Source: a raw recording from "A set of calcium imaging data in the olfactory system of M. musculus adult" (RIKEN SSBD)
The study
In vivo two-photon GCaMP imaging of sensory neuron cell bodies, their axon terminals in glomeruli, and mitral/tufted cells. The collection compares activity during nasal airflow (natural breathing, artificial sniffing or continuous flow) and during odors at several dilutions. Most recordings are narrow strips scanned at about 28 Hz to follow single sniff cycles.

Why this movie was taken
It is one trial of an odor series in a living, tracheotomized mouse. GCaMP3 (brighter when calcium rises) is in mitral/tufted cells, inferred to be dendrites in glomeruli. Odor: acetophenone 1:100 (inferred from the label) for 12 s; onset about 55 s is inferred from sampled trials of the series, not recorded, so the end would be near 67 s. Artificial sniffing, one cycle per 0.6 s (inferred). Both panels show the same 509 x 24 µm strip. Top: fluorescence, gray. Bottom: dF/F against the 48-53 s mean, blurred: black no change; red, yellow, white increasing; blue, cyan decreasing. Detector offset is not subtracted. Frames are 0.106 s apart, each the mean of 3 scans, covering 48.0-75.9 s of an 81 s recording. No motion or bleaching correction; the trial was not chosen for its content.

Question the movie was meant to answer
Does mitral/tufted calcium change around the odor period, in which direction and where along the strip, and does any signal follow the sniff cycle?

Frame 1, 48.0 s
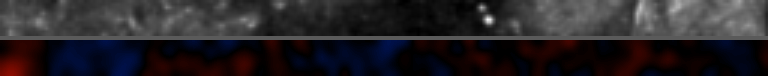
Mitral and tufted cells, the output neurons of the olfactory bulb, carry the GCaMP3 here, and the strip probably crosses their dendritic tufts in several glomeruli. In the mouse bulb, each glomerulus collects axons from sensory neurons expressing one odorant receptor. Those axons release glutamate onto the tufts, and calcium enters through receptors and voltage-gated channels as the cells depolarize and spike. Periglomerular and short-axon cells can restrain both the axon terminals and the tufts, so an odor can raise calcium in one glomerulus and lower it in its neighbor. Airflow alone can also drive sensory neurons, partly through their mechanosensitivity, so each artificial sniff may pace the tufts even without odor. Acetophenone will test how odor input adds to that rhythm.

The tissue is now about 7 s before the inferred odor onset. Finely textured neuropil, probably dendritic tufts, lies on both sides of a dim gap that may be a vessel or sparsely labeled tissue; two compact bright spots beside it could be small processes or cell bodies. Calcium is close to baseline, with weak, patchy rises and dips and one stronger rise at the end of the strip farther from the spots. A single frame cannot separate sniff-locked activity from noise or slight tissue movement.

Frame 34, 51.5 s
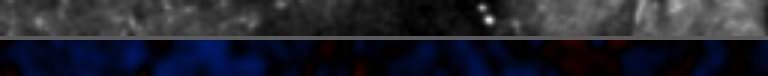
Airflow alone is already pacing some mitral/tufted tufts. Calcium in the neuropil at the strip's far end, and in the neuropil bordering the gap on that side, rises and falls every 0.6 s by about 10%, cycle after cycle. The rise at 48.0 s was the crest of one such pulse, and the dips near 49.7 and 51.5 s are troughs rather than a lull. No odor is present yet, so sensory axons responding to pressure or flow are the likeliest drivers; in other work respiration-locked activity arises mainly from their mechanosensitivity (PMC8007577).

The response is selective. The neuropil between those two regions pulses about half as much, the neuropil beside the two spots by about 3%, and the dim zone and the strip's other end by 2% or less. Glomeruli probably differ in airflow sensitivity because their receptors differ.

The bright spots do not move with the rhythm, which argues against gross tissue movement, though a small local focus change could add to it. The period matches the inferred sniff, and its clock-like regularity fits an imposed airflow better than the animal's own breathing. An odor response must stand out from these pulses.

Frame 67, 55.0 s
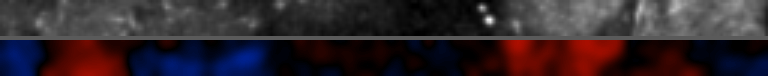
Mitral/tufted tufts in at least two separate territories have just been excited, probably by the first sniff carrying acetophenone. The airflow-paced pulses continue through 54.7 s and ebb to a trough; then, within one 0.1 s step, calcium rises by about 12% in one patch on the far side of the gap and by about 14% in the neuropil beside the two bright spots, with only a faint rise beyond. Both territories also brighten in raw fluorescence while the spots hold their place, which argues against tissue movement.

The rise starts just when the next airflow upswing was due, so it fits odor arriving with an inhalation. It also fits the fast route: odorant receptors open cyclic-nucleotide-gated channels through cAMP, sensory axons fire, and their glutamate depolarizes the tufts, partly through external tufted cells. The steep edges suggest individual glomeruli whose receptors bind acetophenone.

Neuropil on both flanks of the far patch is below baseline, but these flanks are simply at the trough of their airflow rhythm, so the dip is not evidence of odor-evoked inhibition.

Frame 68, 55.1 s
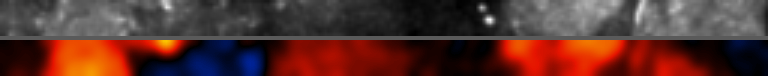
The mitral/tufted tufts are still being driven upward by the same sniff, and more of the strip is joining in. Within about 0.1 s calcium climbs steeply in the far patch and more moderately in the neuropil beside the two spots. Weaker rises now fill the neuropil beyond that and part of the dim zone between the two territories. The spots hold position, so calcium entry explains this better than movement.

Such a steep climb fits a burst of spikes and sustained glutamate input, with GCaMP3's own binding delay smoothing the rise. The later, weaker areas could be glomeruli with less sensitive receptors or slower input, though scattered light may contribute to the dim zone. A compact bright point beside the far patch also rises, perhaps a single dendrite or juxtaglomerular cell.

The far patch's outer flank has returned to about baseline, while its inner flank remains low but has not deepened, so nothing here yet shows odor-evoked inhibition.

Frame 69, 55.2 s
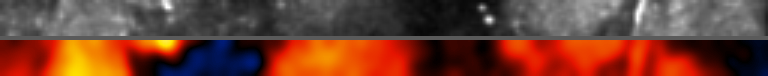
Mitral/tufted tufts in a third territory, between the far patch and the dim gap, now join the response in earnest. Their calcium rise goes from weak to strong in about 0.1 s, and the raw fluorescence brightens too. Scattered light, which I raised for this zone, now looks a poor main explanation: this area climbs while the neuropil beside the two spots levels off or eases slightly, and it stops sharply at the gap and at the low inner flank of the far patch. It is probably a separate glomerulus.

Its lag of roughly 0.1-0.2 s could reflect receptors with lower affinity for acetophenone, so sensory axons reach firing threshold later in the same sniff, or slower recruitment through external tufted cells. The far patch still climbs, so the territories have different time courses, which a shared movement would not easily produce. A thin process beyond the spots also brightens, perhaps a dendrite. The inner flank stays low without clearly deepening, so odor-evoked inhibition remains unproven.

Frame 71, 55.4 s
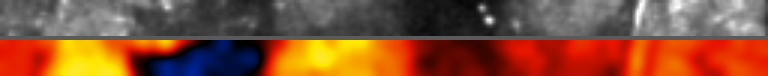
Mitral/tufted tufts at the end of the strip beyond the thin bright process now join, making a fourth, later responding territory. Their calcium is at baseline at 55.2 s, edges up by 55.3 s, then jumps to about +35% in the next 0.1 s, with raw fluorescence brightening too. The spots and process hold position, so calcium entry is likelier than movement.

This start, some 0.4 s after the first, still falls within one 0.6 s sniff. Weaker receptor input or slower recruitment through external tufted cells could explain it. A mitral-versus-tufted difference is less convincing, because both cell types share each glomerulus and, in other work with artificial inhalation, timing did not reliably separate them (PMC7485133).

The third territory has nearly caught up with the far patch, and both are slowing. Neuropil beside the spots keeps easing, perhaps as its sniff-driven input wanes or periglomerular inhibition arrives. The far patch's outer flank now clearly rises. Its inner flank does not: the airflow upswing due there at about 55.3 s is missing, and calcium stays about 5% below baseline. This is the first hint that odor restrains these tufts, probably through interneurons or weaker axonal release.

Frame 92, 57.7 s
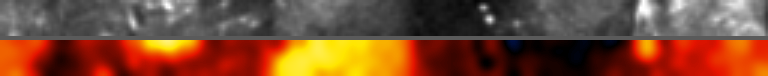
Mitral/tufted tufts now split into transient, sustained and building responders, while sniffs visibly pace them, although acetophenone is presumably still flowing. The far patch peaks near +90% at 55.7 s, then decays to about +15% by 57.7 s, with a small pulse riding on each sniff; neuropil beside the two spots declines smoothly to near baseline. Receptor adaptation, presynaptic GABA-B and dopamine D2 inhibition of axon terminals, or local inhibition of the tufts could each end the drive. In other work the glutamate input itself often fades over repeated inhalations at higher odor concentration (PMC8059884).

The third territory stays strongly active, so the odor has probably not left. It crests at about 55.9, 56.5, 57.1 and 57.7 s and falls by roughly a third between crests. The fourth follows the same rhythm about 0.2 s later, so the two are staggered within each sniff.

The inner flank dips further at 55.5-55.6 s, confirming a brief restraint, then pulses to higher and higher crests, reaching about +20% by 57.7 s. Such growth suggests facilitating input or fading inhibition. The bright process rises to about +80% near 56.8 s and wanes without a clear sniff rhythm, perhaps a slower dendrite.

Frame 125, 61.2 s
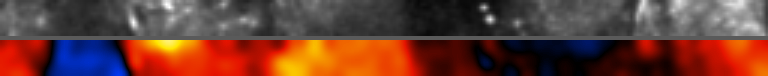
Mitral/tufted tufts in the far patch, among the first to be excited, now swing below baseline while acetophenone is presumably still flowing. Calcium falls under baseline at the patch's outer side by 58.0 s and across it by 58.5 s, then levels off near -15% from about 60 s. Losing only the odor drive would return tufts to their airflow-driven level; going below it suggests that they also lose ongoing input, through adapted sensory axons or weaker release, or that periglomerular or short-axon cells inhibit them. In other work, suppressed mitral/tufted calcium nearly always came with reduced glutamate input (PMC8059884). A slow focus shift or increased blood absorption remains possible, but the sharp borders fit a glomerulus.

The inner flank does the reverse. Its sniff pulses climb to crests near +45-50% at about 60 s, and the small bright point within it pulses even more strongly. The elongated process at the far patch's inner edge brightens too.

The third territory keeps pulsing every 0.6 s while its mean sags, probably as its axons adapt, and the fourth keeps pulsing later in the same cycle. The process beyond the spots fades without a clear rhythm. Neuropil beside the spots stays near baseline.

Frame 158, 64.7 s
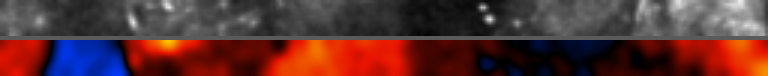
Mitral/tufted tufts have settled into a steady late phase in which each sniff still drives a calcium pulse while the overall drive slowly weakens. The third territory swings by about 20% every 0.6 s, and its crests decline only from about +67% to +60%, as expected if sensory axons are still driven by acetophenone but adapting, perhaps through calcium-calmodulin feedback on their transduction channels.

The inner flank stays clearly raised. Its calcium swings between about +15-25% and +35-45% with each sniff, its crests easing slightly, so its brief lows are sniff troughs rather than a fading response. The small focus within it pulses more strongly and crests just under 0.1 s before its surroundings; it is probably a dendrite or juxtaglomerular cell with its own drive.

The fourth territory pulses as regularly, cresting about 0.16 s after the third, and weakens toward the end of this interval.

The far patch holds near -16% with unchanged borders and only faint pulses, which could be residual input or light scattered from its flanks. Having lasted about 6 s, the low fits ongoing inhibition or reduced axonal release better than brief hyperpolarization after spiking. Neuropil beside the spots stays near baseline.

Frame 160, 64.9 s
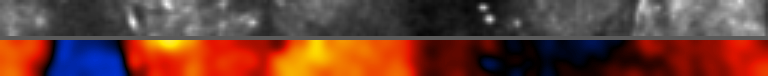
Mitral/tufted tufts on the far side of the gap are climbing on another sniff, the latest in an unbroken series of pulses about 0.6 s apart, so sensory input still reaches them late in the presumed odor period. Within about 0.2 s calcium rises by roughly 20% in the third territory and the outer flank and somewhat less in the rest of the inner flank. The inner flank's small focus rises first and is already past its crest while its surroundings still climb, as if it receives earlier input.

The far patch's deficit becomes only slightly shallower, as if some excitation gets through the inhibition or reduced axonal release without overcoming it; light from its pulsing flanks could also add to this.

The fourth territory falls meanwhile, mainly in the first 0.1 s, because it crests later in each cycle and is still descending from its last pulse. Glomeruli can differ in sniff phase through receptor-input latency and feedforward inhibition. Differing phases with stable structures argue against gross movement, though small focus changes remain possible. Neuropil beside the spots stays near or slightly below baseline, so this pulse is not strip-wide.

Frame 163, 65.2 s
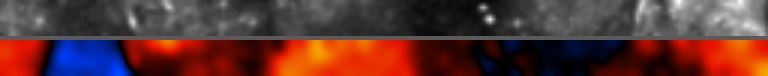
Mitral/tufted tufts on the far side of the gap are now coming down from this sniff's pulse, completing another rise and fall within one 0.6 s cycle. The third territory crests at about 65.0 s, then eases but stays near +40%, so a sniff-paced component rides on sustained odor drive or on calcium that cannot fully clear between sniffs. The inner flank falls stepwise from about +32% to +13%, while its small focus keeps +35%. As sensory axons fall quiet between sniffs, glutamate input would stop and calcium would be cleared, with GCaMP3 unbinding blurring the decline.

The far patch's deficit deepens slightly again, so its shallowing was a brief, sniff-timed rise against continuing suppression.

The fourth territory climbs to its crest meanwhile, again roughly a quarter of a sniff after the third. The delay repeats from cycle to cycle, which suggests that its sensory input or feedforward excitation reaches threshold later in each sniff. Bright structures stay in place. Neuropil beside the spots remains near or slightly below baseline.

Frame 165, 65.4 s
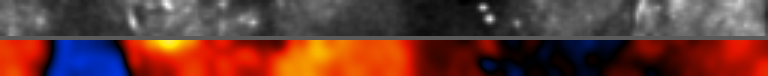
Mitral/tufted tufts on the far side of the gap are being excited again by the next sniff, about 0.6 s after the previous rise began, continuing the regular series seen since the odor arrived. The imposed airflow is not recorded here, so sniff-pacing rests on the period's match to the inferred sniff cycle and on its steadiness.

The inner flank's small focus leads again, jumping by 65.3 s; the rest of the flank edges up, then rises steeply by 65.4 s. The third territory is still easing at 65.3 s and recovers only in the second step. The focus could be an external tufted cell or dendrite with early input, spreading excitation through glutamate and shared sensory drive. Because its crest also comes earlier, by just under 0.1 s in most cycles, easier detection of a stronger signal does not explain the lead.

The fourth territory falls again, consistent with its later phase. The far patch stays suppressed with little clear change. Bright structures hold position, and the staggered phases are hard to produce with one shared focus shift.

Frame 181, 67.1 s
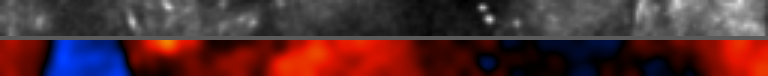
Mitral/tufted tufts on the far side of the gap keep following the sniff rhythm until the drive starts to fail at the end of this interval. The third territory crests at about 65.5, 66.1 and 66.7 s and ebbs at 65.8 and 66.4 s, and the inner flank follows the same cycle. Sensory axons are probably still delivering a burst of glutamate with each odor-laden sniff.

The inner flank's small focus is already high at 65.9 s while its surroundings are low, and it crests before them in each of these cycles. It may be an external tufted cell or dendrite with early input.

The fourth territory crests at about 65.7, 66.3 and 67.0 s, following the third by a fairly steady 0.15-0.2 s. It is neither in opposition to the third nor in step with it.

At 67.1 s the third territory has dropped to about +28%, below every recent trough, and the outer flank is also lower than in any recent cycle, just when the next upswing should be starting. Waning odor drive near the inferred odor end is the likeliest reason, though a late sniff is still possible. The far patch remains suppressed, with no release yet.

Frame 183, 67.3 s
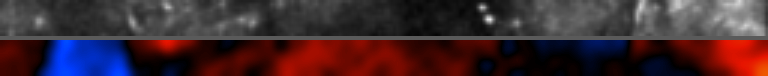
Mitral/tufted tufts on the far side of the gap are losing excitation quickly, and the sniff upswing that should be lifting them now does not come. The third territory drops from about +28% to +16% in two steps over 0.2 s. The inner flank sinks to about +6%, its small focus fades and the far patch's outer flank falls almost to baseline. In every earlier odor cycle calcium would be climbing again by this point.

This is therefore more than an ordinary sniff trough: acetophenone has probably stopped reaching the sensory axons at about the inferred odor end. Calcium is then cleared without being replenished, with GCaMP3 unbinding setting part of the pace. A delayed sniff could still look similar for a moment.

The fourth territory holds near +27% and edges up at the strip's end, as expected if its last odor-driven pulse lags the others. The far patch stays suppressed, without a rebound.

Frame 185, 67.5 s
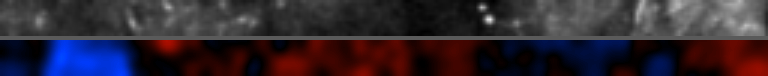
Mitral/tufted tufts across the responding territories are now losing their excitation, probably because acetophenone has stopped reaching the sensory axons. The third territory keeps sinking to a weak, patchy rise, falling with a time constant of about 0.4 s since its last crest, and the far patch's outer flank slips to slightly below baseline. Earlier upswings came about every 0.6 s, so the next should have crested by roughly 67.4 s. Its absence favors loss of odor drive over an ordinary sniff trough, though a weak sniff response could still follow.

The fourth territory falls steeply within 0.1 s and further by 67.5 s, with raw fluorescence dimming too. Its drive therefore lagged rather than persisted, consistent with its later phase. Such decay suggests that glutamate input stops and calcium is cleared promptly.

The inner flank's small focus stays weakly raised. The far patch sinks further, from about -16% in the last sniffs to about -21%, as excitation collapses elsewhere. Odor-laden sniffs were therefore probably still feeding it a little excitation, unless scattered light from its active flanks had masked part of the deficit.

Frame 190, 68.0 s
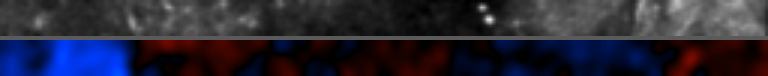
Mitral/tufted tufts are returning toward their airflow-driven level, and the missing recovery supports acetophenone having left. The third territory stays weakly and patchily raised, then subsides close to baseline by 68.0 s without the upswing due around 67.4 s. Its sensory axons have probably lost the odor drive that the sniffs had been pacing.

The fourth territory makes one more modest pulse of about 5% at 67.6-67.7 s, then falls to near baseline, keeping only a small raised patch by the bright process. Its timing matches this territory's late place in the sniff, so it could be a last response to residual odor.

The inner flank's small focus also brightens slightly at 67.6-67.7 s while its surroundings are low, and they recover weakly as it fades. The two are now almost half a cycle apart, unlike the lead of under 0.1 s during odor, so this may be a different, airflow-driven timing rather than the same early input.

The far patch stays deeply suppressed, and its outer flank, excited until 67.3 s, sinks to about -13%. Adaptation of sensory axons or lingering inhibition therefore appears to outlast excitation in both, unless focus or blood absorption has shifted.

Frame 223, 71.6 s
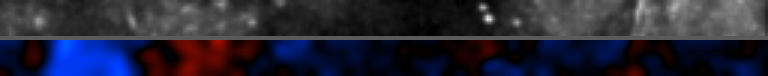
Mitral/tufted tufts have mostly settled back to airflow-driven activity, but recovery differs between territories. The third territory and the patch by the bright process lose their residual rises by about 69.2 s and then hover at or slightly below baseline without a clear rhythm in the third, as expected once acetophenone drive ends.

The outer flank shows what recovery can look like. It bottoms out near -15% at 68.5 s with its airflow pulses almost gone; from about 69.6 s the 0.6 s pulses return while its mean climbs. Sensory axons recovering from adaptation would restore both together. The inner flank returns to baseline and pulses by about 5% with the airflow, with its highest crests, near +8%, from 70.4 s.

The far patch does neither. More than 4 s after the inferred odor end it remains near -21% with the same borders, and the airflow pulses it carried before odor are undetectable. Loss of that ongoing input is what desensitized sensory axons or strongly reduced release would cause; in other work suppressed mitral/tufted calcium usually accompanies reduced glutamate input (PMC8059884). Lasting inhibition is possible too. A focus shift or blood absorption change alone fits the lost rhythm less well.

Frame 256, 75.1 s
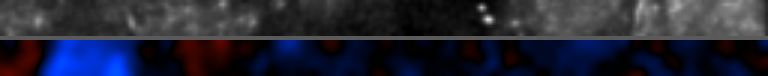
Mitral/tufted tufts are now back to airflow-driven levels nearly everywhere, except in the far patch, which shows no sign of recovery about 8 s after the inferred odor end. Its calcium signal stays near -21% with unchanged borders and no detectable airflow pulse, while the elongated process along its inner edge and the bright point on its outer side hold position. Desensitized sensory neurons supplying less airflow-driven glutamate remain a plausible cause: in other work, a longer 30 s odor exposure depressed glomerular responses for minutes, mainly at the periphery (PMC4585128). Synaptic inhibition alone should probably have eased by now; a blood absorption change is not excluded.

The outer flank has regained its rhythm. Its 0.6 s pulses grow to about 9%, as before odor, and its crests rise above baseline from 73.9 s. The inner flank reaches its highest airflow crest, about +11%, at 72.2 s, then pulses more weakly, with crests of only +3 to +5% until 75.1 s. So neighbors of the silent patch still receive sniff-paced input. No odor-like response returns.

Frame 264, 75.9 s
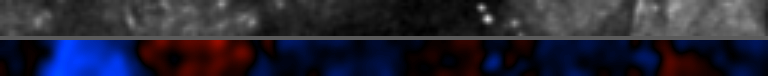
Mitral/tufted tufts in the far patch's flanks are following airflow again, about 8 s after the inferred odor end. The inner flank is still near its crest at 75.2 s, falls to around baseline by 75.5 s, then recovers across the flank by 75.9 s, in time with the pulses of the preceding seconds. Mechanosensitive sensory axons could supply this weak drive.

A compact point on the side of the inner flank nearer the gap brightens from 75.6 s, before its surroundings. It is not the focus that led during odor: that one is at its lowest around 75.7 s and recovers only by 75.9 s. The early lead of the odor-time focus is therefore not repeated, which suggests it depended on odor-driven input.

The outer flank also cycles but is already falling at 75.9 s, while the fourth territory's patch beside the bright process rises later, at 75.4-75.5 s. Such staggered timing fits different sniff phases under airflow.

The third territory stays slightly below baseline without a clear rhythm, so its stronger pulses apparently needed acetophenone. The far patch stays suppressed and unpaced to the end; whether or how it recovers, and whether desensitization or inhibition holds it down, remains unresolved.

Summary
In the olfactory bulb, sensory axons release glutamate onto mitral/tufted dendrites in glomeruli. The resulting depolarization admits calcium, which GCaMP3 reports, while local interneurons can restrain both axons and dendrites.

From 48.0 to 54.9 s, under airflow alone, calcium in both flanks of the far patch pulsed by about 10% every 0.6 s; most other neuropil followed weakly or not at all. At 55.0 s, probably on the first acetophenone-laden sniff, the far patch and the neuropil beside the two spots were excited. The third territory followed at about 55.1-55.2 s and the fourth at 55.4 s. The inner flank instead missed its first airflow upswing, then built up to strong pulses by about 60 s. The spot-side neuropil returned to baseline by about 57.5 s. The far patch peaked near +90%, then sank below baseline from about 58 s. The third and fourth territories and both flanks kept pulsing every 0.6 s until 66.8-67.0 s.

Excitation collapsed at 67.1-68.0 s, probably as the odor left. The outer flank undershot and regained its airflow pulses within a few seconds, but the far patch stayed low and unpaced through 75.9 s.

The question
Yes, calcium changes around the inferred odor period, and the direction depends on place. It rises in several separate territories at 55.0-55.4 s, stays raised in the third, fourth and both flanks, and largely disappears by 68.0 s. The far patch reverses from about +90% to -16%, then -21% after the odor; because detector offset is included, its true fractional loss is larger. Three further trials of the same odor series show the same far-patch sequence.

The signal follows a 0.60 s rhythm throughout. Swings are about 10% in the flanks before odor, about 20-25% in the flanks, third and fourth territories during it, and 5-9% in the flanks after it. The third and fourth carry 2% or less without odor. The regular period, different phases in neighboring glomeruli and bright spots that do not move with it argue for sniff-paced calcium rather than tissue movement. The airflow was not recorded and these trials include no odor-free control, so the link to sniffing and to acetophenone itself remains an inference, though a strong one.

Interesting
1. The far patch stays low about 8 s after the inferred odor end and loses the 4-6% airflow pulses it had before odor, while the outer flank regains its own. Desensitized axons, reduced release or lasting inhibition could explain this. My confidence in a neural cause is moderate to high: the elongated process at its inner edge is visible from the start, brightens during odor and returns, so it does not indicate a lasting focus shift. My confidence in which neural cause is low. Axonal GCaMP, longer recordings, a calcium-independent label and GABA-B blockade would separate them.

2. The inner flank misses one airflow upswing at about 55.3 s, then facilitates over several sniffs, and its small focus crests just under 0.1 s before it during odor. The missed upswing recurs in the three other trials. The focus does not lead before odor, and after odor it trails its surroundings, so the lead seems to need odor. It may be an external tufted cell or dendrite with early input. My confidence is high for the timing and low for identity and mechanism. Glutamate imaging and cell-specific labeling would test it.

3. The fourth territory starts about 0.4 s late and then crests 0.13-0.18 s after the third in nearly every sniff. Receptor affinity or feedforward inhibition could set its timing. My confidence is high for the lag and low for mechanism. Varying odor concentration and sniff rate while imaging axons and tufts would test it.

